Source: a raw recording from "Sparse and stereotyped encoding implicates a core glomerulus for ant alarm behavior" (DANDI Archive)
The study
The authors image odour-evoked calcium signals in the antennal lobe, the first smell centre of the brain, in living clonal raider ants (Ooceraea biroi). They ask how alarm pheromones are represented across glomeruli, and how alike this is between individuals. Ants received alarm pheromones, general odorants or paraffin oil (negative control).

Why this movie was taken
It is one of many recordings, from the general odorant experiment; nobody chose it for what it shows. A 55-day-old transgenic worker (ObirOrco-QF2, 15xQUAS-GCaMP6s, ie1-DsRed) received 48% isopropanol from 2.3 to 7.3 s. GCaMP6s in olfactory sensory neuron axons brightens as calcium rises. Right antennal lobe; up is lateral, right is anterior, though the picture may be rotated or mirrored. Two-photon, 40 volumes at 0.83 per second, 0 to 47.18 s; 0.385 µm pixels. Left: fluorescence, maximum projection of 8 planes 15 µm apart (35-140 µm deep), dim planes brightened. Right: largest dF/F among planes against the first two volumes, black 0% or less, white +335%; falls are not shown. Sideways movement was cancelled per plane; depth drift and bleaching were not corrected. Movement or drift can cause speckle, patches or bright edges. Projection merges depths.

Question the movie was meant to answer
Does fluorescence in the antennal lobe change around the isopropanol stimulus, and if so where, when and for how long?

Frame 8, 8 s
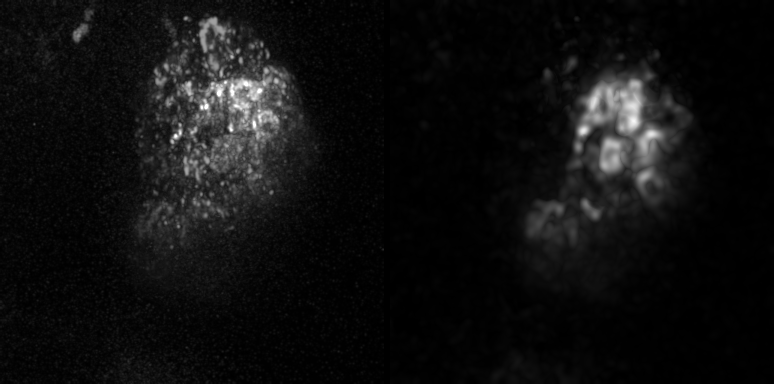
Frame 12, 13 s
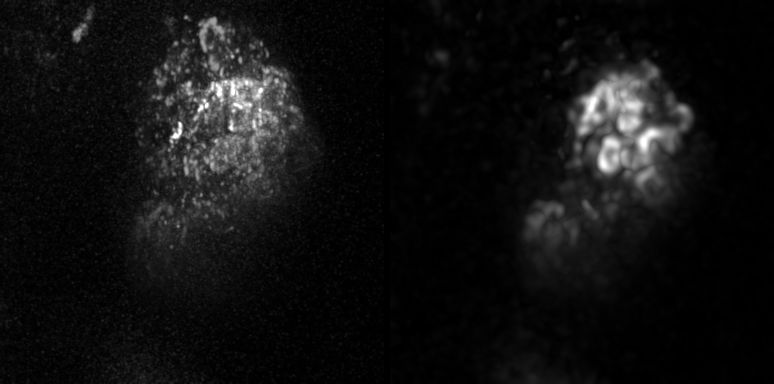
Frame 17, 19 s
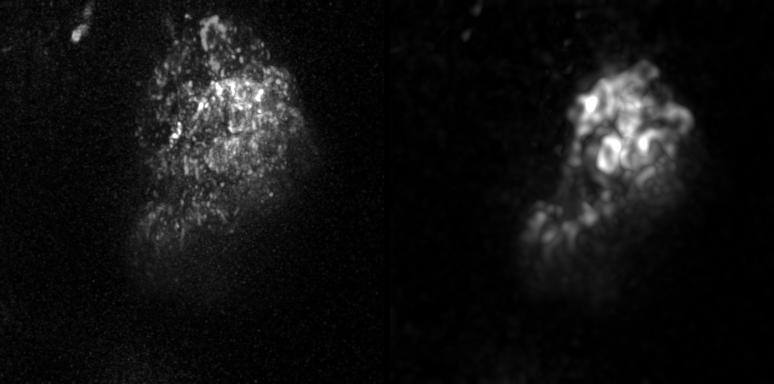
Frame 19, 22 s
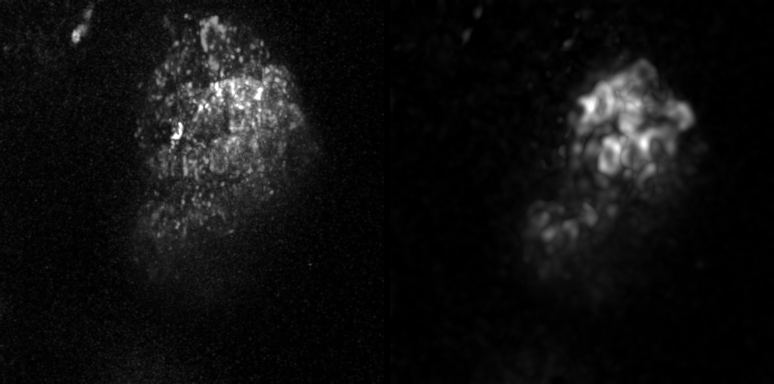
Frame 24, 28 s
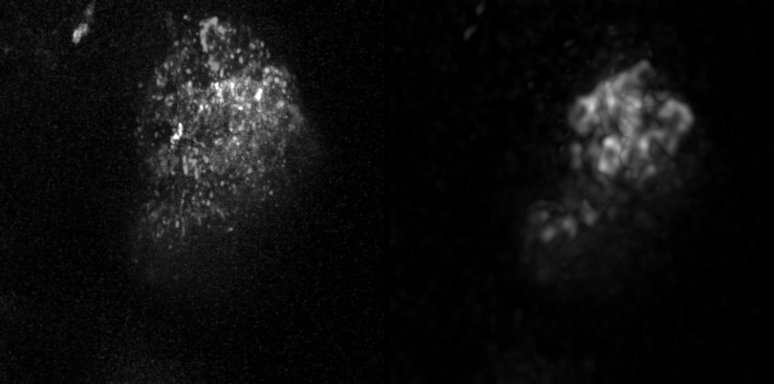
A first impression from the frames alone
Axonal calcium grows after the odour stops and is still raised about 40 s later. Seen: the cluster average rises from about +85% at odour offset to about +105% on the plateau, holds until about 21 s, falls to about +78% by 28 s and then nearly levels off. Known: GCaMP6s decays within seconds, so sensor lag alone cannot explain this. Inference: alcohol may linger at the antenna, receptor neurons may keep firing, or terminals may keep calcium (mitochondrial release, slow extrusion, loss of presynaptic inhibition) without matching spikes. The growth after offset is harder to explain by vapour that is only clearing. A repeat trial in this ant fell to about 30% of its peak, so the late plateau varies between trials.

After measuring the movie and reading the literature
Ant smell-nerve calcium outlasts a brief alcohol puff
In one recording from one ant, average calcium in a group of smell-nerve endings rose slightly further after a 5-second isopropanol puff and was still high 40 seconds later, but a repeat in the same ant faded by about two-thirds, and odour lingering at the antenna was not ruled out.

The cause is untested: there is no vapour trace, spike recording, vehicle trial or calcium-independent channel. What follows describes a signal from one ant.

The average response is real. In a region fixed at odour offset, dF/F was +163% at 7.3 s, +194% at 13-18 s, +198% at its 19.4 s peak, and about +132% from 28 s to the end. Unreferenced brightness agrees: 55.9, 110.7, 117.8 and 98.3 before, at offset, on the plateau and late. Thus the long plateau is large and the growth modest.

Growth is not general. Of 34 unselected tiles, 19 grew by over 10%, 4 fell and 11 changed little; 28 stayed above half their offset level. But among 11 spots chosen because they were brightest at offset, 3 grew and 7 fell. My earlier 13 of 20 had favoured late risers. The average therefore grows mainly by added or shifted area.

Could processing make this? Quiet tissue changed little, apart from a brief rise from 60 to 67, and kept its texture; the same test exposed motion elsewhere. Drift is unlikely to create the whole plateau. Yet the right panel keeps the largest rise among eight depths and hides falls, so slow depth drift could contribute to growth and to the changing map. Fine texture inside the cluster declined gradually, 0.91 to 0.53, and also in the repeat, so map change is not good evidence of new activity.

One of five other movies shared the behaviour: ethylpyrazine in the same ant. None of three other isopropanol trials did. The same-ant repeat fell to 32% of offset; the other two were weak early and unreliable late. The pheromone trial in another ant fell to 8%, so neither the sensor nor the general protocol forces a plateau.

Late peaks are ordinary here. The response starts about 2 s or more after the nominal valve opening, and a related paper measures 'peak' at frames 9-14, after nominal offset. Odour lingering at the antenna and slow neuronal calcium are both plausible, and the data cannot divide them. Divergence among spots exceeds frame noise, but different receptor affinity or drift could produce it.

The nearest work I opened found 40-90 s calcium responses to 5 s odours in fly receptor-neuron terminals, with a store-dependent delayed component. What is left as new is an instance in an ant. The source paper could not be opened. The first reader's list of causes remains possible; the claim that post-offset growth argues against vapour is weakened by delayed delivery and by the spots that fell.

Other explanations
1. Lingering or slowly rising vapour as sole main cause: 40%. For: 48% odour, late onset, restrained antennae, no vapour trace found in the passages read. Against: isopropanol is volatile; same-ant repeat decayed. Needed test, a photoionisation trace, cannot be run. 
2. Persistent receptor firing: 20%. For: fly ab1A fires for minutes after some ligands. Against: ligand-specific there; no electrophysiology here. 
3. Terminal calcium without matching spikes: 20%. For: fly stores precedent. Against: nothing here separates calcium from spikes; no evidence for mitochondria. 
4. Spontaneous or state-dependent activity added to the response: 10%. For: irregular late rises in 15991638. Against: that movie fails the texture test; here onset follows the odour. 
5. Motion, drift, projection or display producing the whole plateau: 5%. Drift could, however, produce part of the late map change and part of the modest growth, because the largest dF/F of 8 planes is kept and falls are hidden. Against it for the plateau: unreferenced brightness nearly doubled while quiet tissue hardly changed. 
6. GCaMP6s decay alone: under 5%; it cannot give later growth.

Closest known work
Nearest: PMC3226658 (opened by passages): fly receptor-neuron axon terminals, 5 s odour, first responses lasting about 67, 40 and 90 s, shorter on repetition, with a delayed store-dependent component. Same: compartment, pulse length, long tail. Differs: fly, aequorin, other odours, pharmacology. Left as new: only a recorded instance in an ant, with two odours in one animal. 
PMC5960692 (opened by passages): fly receptor-neuron axons have prolonged responses and post-odour patterns unlike the odour pattern, with vapour measured. Differs: dilute odours, fly. 
PMC4735300 (opened by passages): minutes of firing after 0.5 s of particular ligands; mentions pyrazine-class ligands. Differs: spikes, one receptor. 
PMC6581506 (opened by passages): terminal calcium sustained during ongoing odour while firing adapts. 
PMC11265976 (opened): same line, odours and methods; peak window after offset; no isopropanol plateau found in the passages read. 
PMC13733831 (abstract only): spontaneous activity in pupal ants. 
PMC9925048 (not opened, listing only): several firing-time motifs in locust receptor neurons.

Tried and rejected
Spots chosen at their brightest time: biased towards growth, replaced by unselected tiles. The earlier use of a 0.99 late-late map correlation as evidence of stable reorganisation is withdrawn: moving or drifting movies give 0.91-0.92 too. Map change as evidence specific to this trial is also withdrawn: the map correlation to 7-10 s falls to 0.33 here but to 0.26 in the decaying repeat and 0.06 in the pheromone movie. In-cluster left-panel texture falls gradually, 0.91 to 0.53, and to 0.60 in the repeat: activity change and slow drift cannot be told apart there. Duplicate frames, clipping, background and sideways shift do not explain the plateau. Trial order by file number was not assumed. Tiles and spots are not glomeruli; tiles are neighbours, not independent samples.

